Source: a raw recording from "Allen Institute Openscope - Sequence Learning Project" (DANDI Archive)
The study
Head-fixed mice on a running wheel passively watch three 2 s greyscale natural movie clips (A, B, C) while a multi-plane two-photon microscope images four visual cortical areas at two depths each. Sessions in random order come before and after training sessions, in which A-B-C is repeated for 50 min, then 20 min of random order. The collection was made to ask whether cortical neurons come to predict a learned sequence, and whether this is common to several areas.

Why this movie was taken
It is one unselected excerpt of many, from a training session (repeats 84-94 of 500; one earlier training session on record), 8 min in. Awake female mouse 686385, Cux2-CreERT2;Camk2a-tTA;Ai93(GCaMP6f), 161 days old; anteromedial visual cortex (AM), 275 µm deep. GCaMP6f in upper-layer excitatory neurons brightens when a cell fires. Left: fluorescence. Right: dF/F against each pixel's median in the clip, black 0% to white +33%; flickering speckle is noise. 142 frames, 0 to 59.25 s, about 0.42 s apart, each averaging 4 raw frames; motion-corrected, smoothed; 1.2 µm pixels. Clips run back to back: A at -1.2 s, B 0.8, C 2.8, A 4.8, and so on every 2 s. Recorded running speed is 0 throughout.

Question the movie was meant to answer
Which cells, if any, change in brightness, when, and is there any relation to the clips?

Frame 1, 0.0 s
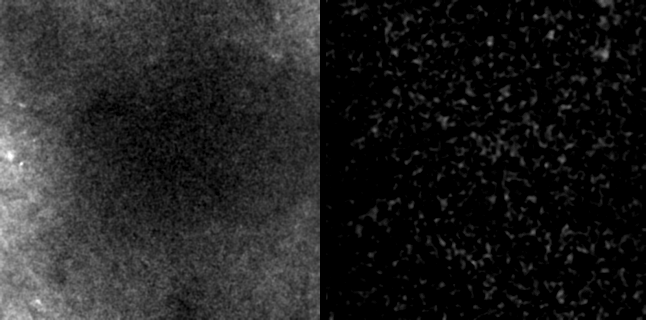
The tissue is upper cortex in AM, a higher visual area, where excitatory pyramidal neurons receive input from primary visual cortex, thalamus and other cortical areas. When one of these neurons fires, calcium enters through voltage-gated channels and binds GCaMP6f, which brightens within about a tenth of a second and fades over several tenths, so a 0.42 s frame reports bursts better than single spikes. The mouse is awake and still, and has already seen A-B-C dozens of times today. The experiment asks whether these cells merely respond to each clip or come to anticipate the next; a clip-locked cell should recur every 6 s.

At this moment, 1.2 s into clip A, the population looks quiet. The dF/F map holds mostly scattered speckle no larger than noise, and only one or two slightly stronger patches near the upper lateral edge of the field could be real activity. Resting fluorescence is diffuse neuropil, the mesh of dendrites and axons, with few distinct cell bodies; a few bright puncta at one edge may be processes or small, strongly labelled structures. The broad dim centre probably reflects shadowing by an overlying vessel or weak labelling, so silence there is weak evidence that its neurons are not firing.

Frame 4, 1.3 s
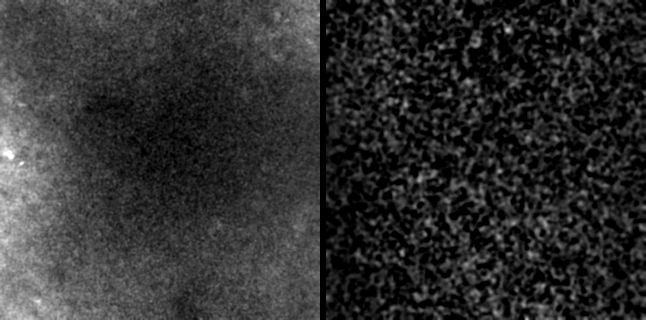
One small group of processes, or a single neuron with its dendrites, fired briefly late in clip A. A compact patch with a hazy surround rose out of the speckle at 0.4 s on the lower flank of the dim centre, far from the bright puncta. It was weaker at 0.8 s, when B began, and lost in the background by 1.3 s. That fast rise and sub-second fade fit a short burst reported by GCaMP6f. Its response to A remains a guess until it recurs near 6.4 s.

The stronger patch flagged at 0.0 s was barely detectable at 0.4 s and returned in the same place at 0.8 s, so it is probably real, intermittent activity.

By 1.3 s, half a second into B, dF/F is raised across the whole field with no cell standing out. Most of the rise falls after B onset, so many dendrites and axons of the neuropil are probably receiving input driven by the new clip, although a smaller rise had begun earlier. The brightly labelled tissue gains about twice as much light as the dim centre, which fits GCaMP6f in neuropil better than a uniform change in background light.

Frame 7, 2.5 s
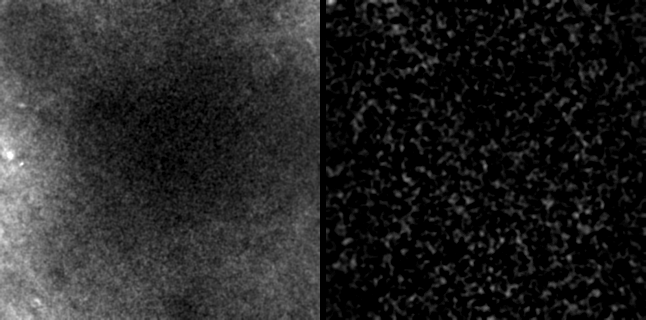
No neuron in the body of the field gives a clear burst during the rest of clip B. The field-wide rise peaks at about 1.7 s, 0.9 s into B, then falls through 2.1 s to well below its earlier level at 2.5 s, while B is still playing. Slightly stronger spots toward the lower part of the field at 1.7 s do not hold into the next frame, so they cannot be told from noise.

Synchronised neuropil input fading as GCaMP6f releases calcium could fall this fast, and a rise early in the clip with a fall later in it is what a response to B onset would give. The tissue stays in place through the fall and its fine structure matches the average as well as before, so brain movement is a weaker explanation, though a small change in depth is not measured directly.

One compact patch at a far corner is already visible at 1.7 s, strongest at 2.1 s and weaker by 2.5 s. It could be a cell cut by the border, firing once. A link to B would need recurrence near 8.1 s.

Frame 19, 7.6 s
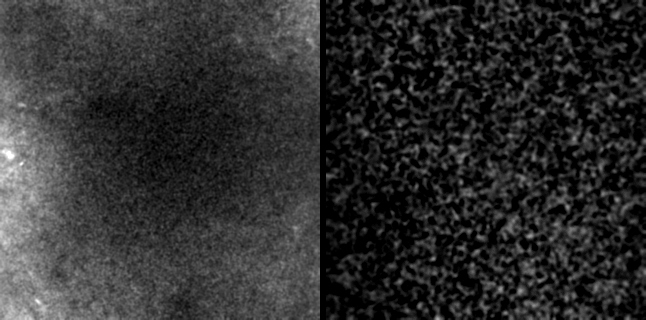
Two neurons cut by the upper border fire strong bursts, one during C and one just after A begins. The first brightens at 3.4 s, exceeds the dF/F ceiling at 3.8 s, 1.0 s into C, and is nearly gone by 4.2 s. The second is silent at 4.6 s, exceeds the ceiling at 5.0 s, 0.2 s into A, peaks near 5.5 s and fades through 6.3 s to baseline by 6.7 s. Raw fluorescence brightens in both places, and the tissue is not displaced, so spiking is likelier than a border shift. The second cell's onset fits a response to A onset better than late C, though anticipation is not excluded; recurrence near 9.8 s and 11 s would support clip links.

Weaker compact patches appear briefly elsewhere, perhaps firing by other cells. The processes seen at 0.4 s stay dark through 5.9-6.7 s, weakening their link to A.

From 7.1 s, 0.3 s into B, neuropil brightens broadly and is high at 7.6 s, with the smallest fractional rise on the side of the bright puncta. This echoes the previous B one cycle earlier, and smaller rises follow the changes to C (3.4 s) and A (5.0 s), so shared visual input is becoming plausible; two cycles cannot exclude chance.

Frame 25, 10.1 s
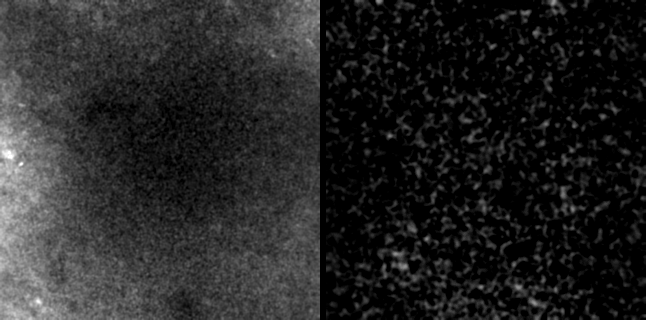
Two or three small groups of neurons or processes probably fire briefly during clip C, while broad activity fades. The clearest is the upper-border neuron that burst at 3.8 s. It brightens again at 9.7 s, 0.9 s into C, and is weaker at 10.1 s, as expected if GCaMP6f is releasing calcium. Both events fall about 1 s into C, one cycle apart, which makes it a candidate for a C response, although the second burst is less than half as strong.

At 9.2 s, 0.4 s into C, a hazy patch rises on the flank of the dim centre away from the bright puncta and is gone by 9.7 s. It lies more than 100 µm from the group seen at 0.4 s, so it is different tissue and says nothing about that group's link to A. A faint patch in the lower field at 10.1 s is too weak to call firing.

The neuropil stays raised to the end of B, with its strongest area in the lower field by 8.8 s, then drops field-wide by 9.7 s. Last cycle this drop came within B, so the duration of the response is not fixed even if its start is. The tissue keeps its position, so the drop does not need movement to explain it.

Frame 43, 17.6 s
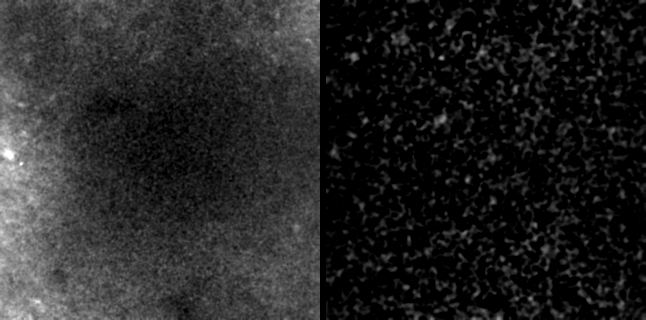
Separate neurons fire brief bursts across all three clips, while the neuropil again brightens during B. At 11.8 s, 1.0 s into A, a cell on the flank of the dim centre away from the puncta exceeds the dF/F ceiling and a weaker one fires below the bright puncta; both are gone by the next frame. At 13.4 s, 0.6 s into B, a cell near the upper corner bursts while another in the upper field, already active at 13.0 s, fires too. At 16.0 s, in C, a structure beside the main punctum brightens strongly with a short process. At 17.2 s, 0.4 s into A, two cells between the puncta and the dim centre are active and have largely faded by 17.6 s.

The border neuron that burst at 5.0-6.3 s is dark at the matching moment of A, weakening its link to A; a faint event there at 14.3 s, in B, does not help it.

Neuropil peaks at 13.4 s, 0.6 s into B, and has fallen by 14.7 s, still in B. This is the third successive B with a rise, and smaller rises follow A onset at 10.9 and 17.2 s, so shared visual input to many dendrites and axons becomes more plausible.

A thin process below the puncta lights up at 11.3 s for one frame, probably a dendrite or axon filling with calcium, since nothing else is displaced.

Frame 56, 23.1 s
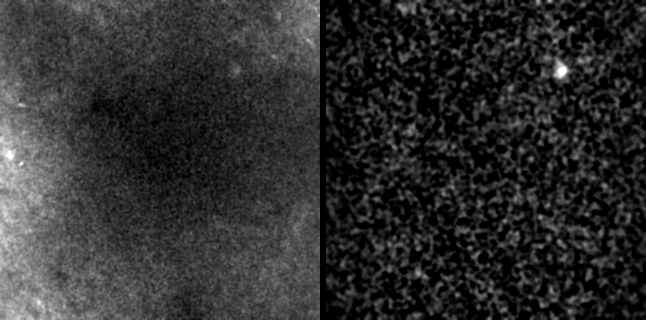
Individual neurons fire strong bursts at different points in the sequence, and one now repeats at the same moment of B. The cell near the upper corner beyond the dim centre brightens at 19.3 s, 0.5 s into B, peaks at 19.8 s and is gone by 20.2 s. It is the cell that burst at 13.4 s, 0.6 s into B, almost exactly one cycle earlier, so a response to B becomes plausible. The border neuron of 5.0 s is again faintly active late in B, at 19.8-20.2 s, as at 14.3 s. A third upper-field cell fires at 18.9 s, just as B begins, and fades at 19.3 s.

Another upper-field neuron is absent at 22.7 s and exceeds the dF/F ceiling at 23.1 s, 0.3 s into A, where raw fluorescence also shows a rounded spot about the size of a cell body. The tissue is not displaced, so spiking explains these better than movement. Recurrence near 25.3 s and 29.1 s would support clip links.

Neuropil rises in a fourth successive B, at 19.3 s, and also soon after the changes to C at 21.0 s and to A at 23.1 s. It is therefore not specific to B, but its timing fits a response to each clip change. The patches seen at 16.4-17.2 s do not clearly return at 22.3-23.1 s, weakening their clip link.

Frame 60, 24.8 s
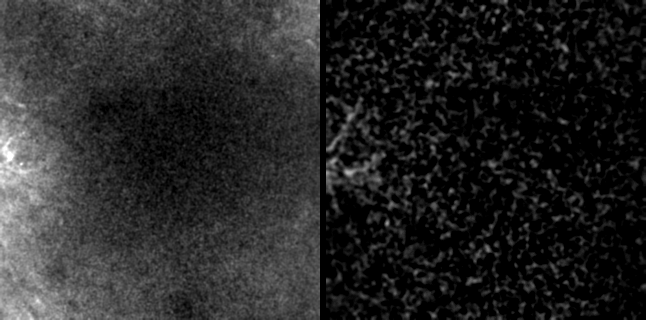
Several neurons take turns firing during clip A rather than the local population bursting together. The upper-field cell seen at 23.1 s is lost by 23.5 s and only faintly visible at 24.0 s, perhaps a weaker second event. A neuron cut by the upper border exceeds the dF/F ceiling at 23.5 s, 0.7 s into A. It dims at 24.0 s and is almost gone by 24.4 s, as expected for a burst followed by GCaMP6f decay, and raw fluorescence agrees. Weaker patches, a hazy one in a lower corner at 23.5 s and two small ones at 24.4 s, one below the puncta and one far across the field, each last one frame, so firing there is only possible. The patch below the puncta lies about 30 µm from the cell active there at 11.8 s, so it is probably a different cell.

At 24.8 s, as B starts, thin branching processes light up around the bright puncta in both views, for one frame. The field is not displaced and structures elsewhere keep their appearance, so they are probably dendrites or axons filling with calcium, though a local focus change cannot be ruled out. Onset this close to the change is early for a response to B; recurrence near 30.8 s would support a clip link.

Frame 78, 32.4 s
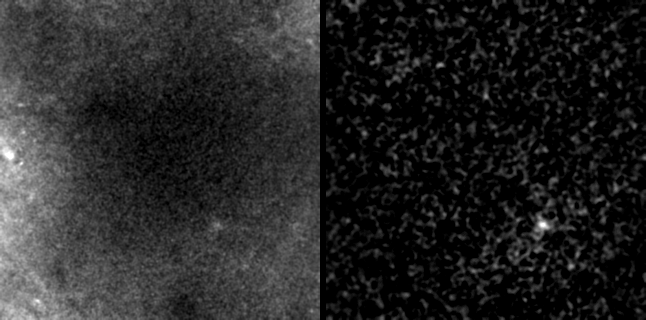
Individual neurons keep firing briefly at different places, and two now recur at matching moments of a clip. The cell below the bright puncta exceeds the dF/F ceiling at 29.8 s, 1.0 s into A. It is the cell that fired at 11.8 s, also 1.0 s into A, three cycles earlier, which makes it a candidate for A, although it was silent in the two A clips between. The upper-corner cell fires at 31.5 s, 0.7 s into B, its third burst at this moment of B after 13.4 and 19.3 s. The border neuron of 5.0 s again shows weak activity late in B, at 26.1 and 31.9 s.

Other cells fire without such a match. An upper-field cell exceeds the ceiling at 26.1 s, in B, and fades at 26.5 s. At 26.9 s, just as C begins, a border cell and two neighbouring structures below the puncta light up together for one frame. At 32.4 s, 1.6 s into B, the lower-field cell or processes of 0.4 s fire again; that first burst came late in A, so they are not locked to A. These appear in raw fluorescence while the tissue stays in place, so spiking fits better than movement.

The branching processes are absent at 31.1 s, weakening their link to B. Neuropil rises at the changes to C (26.9 s) and A (29.0 s) but hardly in these two B clips.

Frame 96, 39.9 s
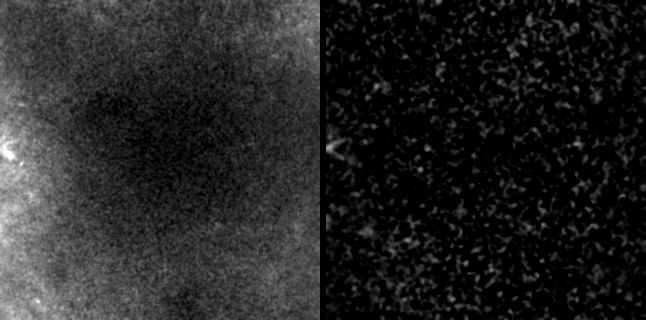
Neurons still fire singly and briefly, and the best candidate for clip A now fires in B. The cell below the bright puncta is bright at 37.0 s, only 0.2 s into B, exceeds the dF/F ceiling at 37.4 s and is gone by 37.8 s. It lies exactly where cells fired at 11.8 and 29.8 s, so it is the same neuron, and its activity is not exclusive to A; at the matching moment of the preceding A, near 35.7 s, it shows at most a trace. Raw fluorescence shows the burst too, while nearby puncta barely change, favouring spiking.

The lower-field cell of 32.4 s fades over 32.8-33.2 s and is silent by 33.6 s, with nothing at 38.7 s, near the matching moment of B. Small upper-field patches appear at 34.9 s as A begins; one strengthens at 35.3 s, enough to call brief firing, and is gone by 35.7 s. The upper-corner cell is silent at 37.4 s, skipping this B, while the border neuron is again weakly active late in B, at 38.2 s.

At 39.9 s, in C, branching processes reappear at the bright puncta for one frame, so a B-specific response is less likely. Neuropil rises after the changes to C at 33.2 and 39.1 s and to B at 37.4 s, and is low late in B at 38.7 s.

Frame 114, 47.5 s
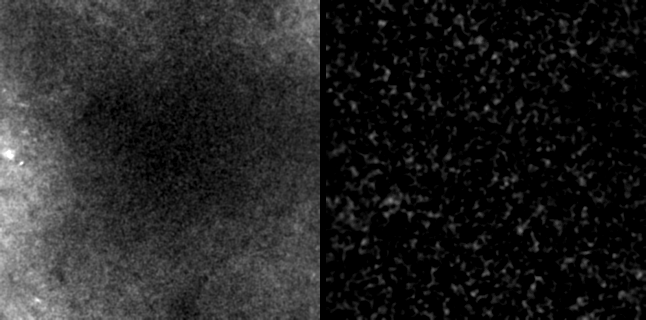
Neurons near the edges of the field fire briefly, while broad activity rises after some clip changes and falls before the next. At 40.8 s, at the very end of C, a cell near the border opposite the bright puncta fires strongly, and at 41.2 s only a weak, hazy remnant is left. A second cell, cut by that border and higher up, brightens at 41.2 s, 0.4 s into A, exceeds the dF/F ceiling at 41.6 s and is gone by 42.0 s. The two bursts are thus successive, not simultaneous, and fit spiking followed by GCaMP6f decay; the tissue is not displaced. The small patches at 43.7-44.1 s, in B, are too weak and brief to call firing with confidence.

Neuropil is raised across nearly the whole field at 45.0 s, 0.2 s into C, then falls below its earlier level by 46.2 s, still in C, and rises again at 47.1 s, 0.3 s into A. The brightly labelled tissue gains most light, so this fits neuropil responding to the clip change better than uniform background light.

At 47.1 s a thin process with a bright spot lights up beside the puncta for one frame. At 47.5 s, 0.7 s into A, a faint hazy patch lies below the puncta, about 50 µm from the cell that fired at 29.8 s, so it is not that cell.

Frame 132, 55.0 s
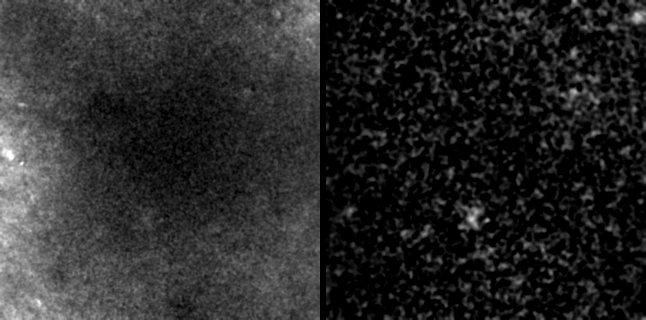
The cell below the bright puncta fires strongly in two successive A clips, reviving its link to A. At 47.9 s, 1.1 s into A, it exceeds the dF/F ceiling, with a neighbouring structure lit beside it, and has nearly faded by 48.3 s. At 53.8 s, 1.0 s into A, it brightens weakly in the same place, bursts at 54.2 s and is still active at 54.6 s. With 11.8 and 29.8 s, four of its five bursts begin 1.0-1.1 s into A, though it was silent in most A clips and also fired early in B at 37.0 s. A real but unreliable response to that part of A is therefore likely, without being proven. A second cell farther into the lower field also fires at 54.2 s.

Thin branches below the puncta light up in both views at 50.0 s, 1.2 s into B, for one frame. Their shape fits calcium entering dendrites, and the tissue is not displaced.

Neuropil rises by 50.0 s, again after the change to C at 51.3 s, falls by 52.5 s, and rises around and below the puncta at 53.8 s.

At 55.0 s, 0.2 s into B, a lower-field patch, probably a neuron and nearby dendrites, brightens, with weaker activity in the upper field. Late A, anticipation of B and spontaneous firing all remain possible there.

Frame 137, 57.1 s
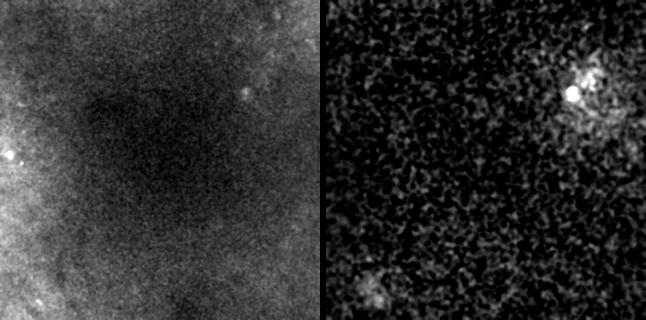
At least two neurons in the upper field burst within about two seconds. The cell beside the dim centre, faintly active at 55.0 s, brightens strongly at 55.5 s, 0.7 s into B. It fades by 56.3 s, then bursts harder at 57.1 s, 0.3 s into C, as a rounded spot in raw fluorescence. Its hazy surround probably includes its own dendrites and active neighbouring neuropil. Firing in both B and C argues against selectivity for one clip, although a response to C onset is possible; recurrence would fall near 63.1 s, after the movie ends. A cell near the upper border exceeds the dF/F ceiling at 55.5 and 55.9 s, and is nearly gone by 56.3 s. The border neuron of 5.0 s is again weakly active late in B, at 56.7 s.

Below the bright puncta, a patch and thin branches light up at 56.3 s, late in B. The branches vanish by 56.7 s, while the patch fades more slowly, becoming ring-like. This could be a cell body with a GCaMP-poor nucleus and its dendrites. The punctum it overlaps seems to change shape, but the rest of the field is not displaced, so movement is not needed to explain it.

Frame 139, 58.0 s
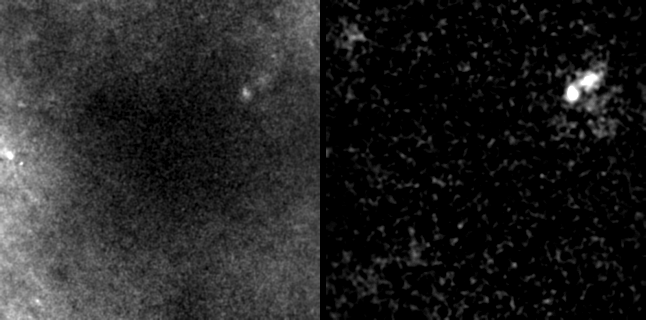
Two neighbouring structures in the upper field are now active together during clip C, in the strongest local burst so far. The rounded cell beside the dim centre about doubles its fluorescence at 57.6 s, 0.8 s into C, and has lost roughly 40% of that rise by 58.0 s, although both frames exceed the dF/F ceiling. The larger structure next to it, about 20 µm away, is already active at 57.1 s, also peaks at 57.6 s and dims by 58.0 s. A rise over 57.1-57.6 s implies more than one spike, probably a burst that ends by about 57.6 s, after which GCaMP6f decays.

Because the two rise and peak together, here and at 55.5 s, they could be a cell body and dendrite of one neuron or two coupled neurons; their timing does not separate them. Both show in raw fluorescence.

The hazy surround also peaks at 57.6 s, then shrinks, so it probably includes their dendrites and local axons. Neuropil elsewhere rises after the change to C and falls by 58.0 s, and the patch below the puncta fades, but the strong burst itself is local. If there are two cells, shared visual input or mutual excitation could couple them. No such burst occurred in any earlier C, so a link to C is not supported.

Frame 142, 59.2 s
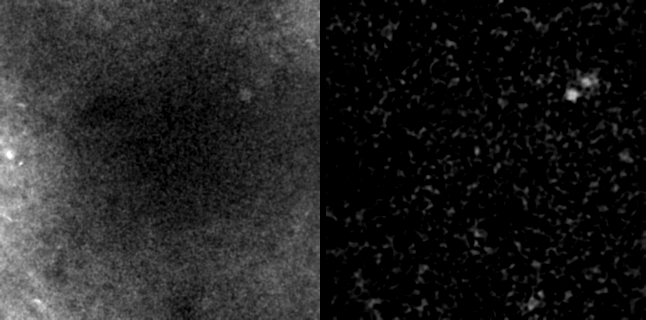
The two upper-field structures are winding down as C gives way to A at 58.8 s, and calcium clearance probably now outweighs new entry. The hazy surround is mostly gone by 58.4 s. Elsewhere, thin processes clear calcium faster than cell bodies, though active neighbouring neuropil falling silent would look the same. The rounded cell falls to about a third of its peak by 58.4 s, holds at 58.8 s and halves again by 59.2 s, so a few further spikes near the end of C may have slowed its decay. The larger structure falls in parallel, to about a third of its peak by 58.8 s. This shared time course fits one neuron and its dendrite as well as two coupled neurons.

No neuron clearly responds to this A onset; a lower-border patch at 59.2 s lasts one frame. Across about ten cycles, AM neurons fired sparsely, and most showed no fixed relation to the clips. Three are exceptions worth testing: the upper-corner cell burst 0.5-0.9 s into B in three cycles, the border neuron was weakly active late in six B clips, and the cell below the puncta fired about 1 s into four A clips. Field-wide fluorescence was higher just after a clip change than just before it in 24 of 29 changes, against 4 of 29 for the middle of clips. Visual input therefore reached this tissue, while anticipation remains untested here.

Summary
Upper-layer pyramidal neurons in AM, a higher visual area, fire when their combined inputs bring them to threshold. Spikes admit calcium, and GCaMP6f brightens, then fades over several tenths of a second. Over about ten A-B-C cycles in a still mouse, firing was sparse. Single cells burst briefly at different places and moments, including the field border (3.8, 5.0-6.3, 23.5, 41.6 s), the flank of the dim centre (11.8 s), the upper field (23.1, 26.1, 55.5 s) and the lower field (0.4, 32.4 s). A few recurred at a fixed moment of a clip: an upper-corner cell in B (13.4, 19.3-19.8, 31.5 s) and a cell below the bright puncta in A (11.8, 29.8, 47.9, 53.8-54.6 s), which also fired in B (37.0-37.4 s). Neuropil, the mesh of dendrites and axons, tended to brighten by 1-2% just after each clip change and fade before the next. Thin branches near the puncta lit up for single frames. The strongest local burst, by two neighbouring upper-field structures, began around 55.0 s, peaked at 57.6 s and was fading at 59.2 s. The tissue stayed in place to within about 0.4 µm.

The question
Largely answered for which cells change and when; partly for the clips. Many cells clearly brighten in both views without displacement, so spiking is likely. Field-wide fluorescence is related to the clips: it was higher just after than just before 24 of 29 changes, but only 4 of 29 times around mid-clip. The brightest tissue gained most, so neuropil is the likely source, though some stray screen light is not excluded. In V1, neuropil responds more reliably to visual stimuli than single cells do (PMC5519560). Single-cell links are weaker. The upper-corner cell fired 0.5-0.9 s into B in three of ten cycles, more regularly than chance across the field; in two other excerpts of this mouse it fired in A or C too, so it has no fixed preference for B. A border neuron was weakly active late in six B clips but burst hardest in A. The cell below the puncta began four of five bursts 1.0-1.1 s into A. Such unreliable responses are not unusual: V1 responses to natural movies are sparse episodes of variable strength (PMC8397750). Anticipation cannot be told from response within a fixed order.

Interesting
1. Two adjacent upper-field structures are active together at 55.5 s and from 57.1 s, rising, peaking and decaying in parallel. They were also co-active in two other excerpts of this mouse, so co-activity is certain, but one neuron with its dendrite and two coupled neurons are equally possible. A structural stack would decide.

2. Branching processes by the bright puncta light up at 24.8 and 39.9 s, and below them at 11.3, 50.0 and 56.3 s, in different clips. With no displacement of the field they are probably dendrites or axons filling with calcium, with moderate confidence. A calcium-independent red label would separate calcium from a local change of focus.

3. Neuropil follows the clip changes at 2 s intervals in a mouse that is not running. In a random-order excerpt from the same mouse three days earlier no such rhythm stood out, which could reflect order, state or chance. Comparing fixed and random order over whole sessions, with pupil size and the simultaneously imaged planes, could test whether the rhythm is sensory, learned or arousal-dependent.

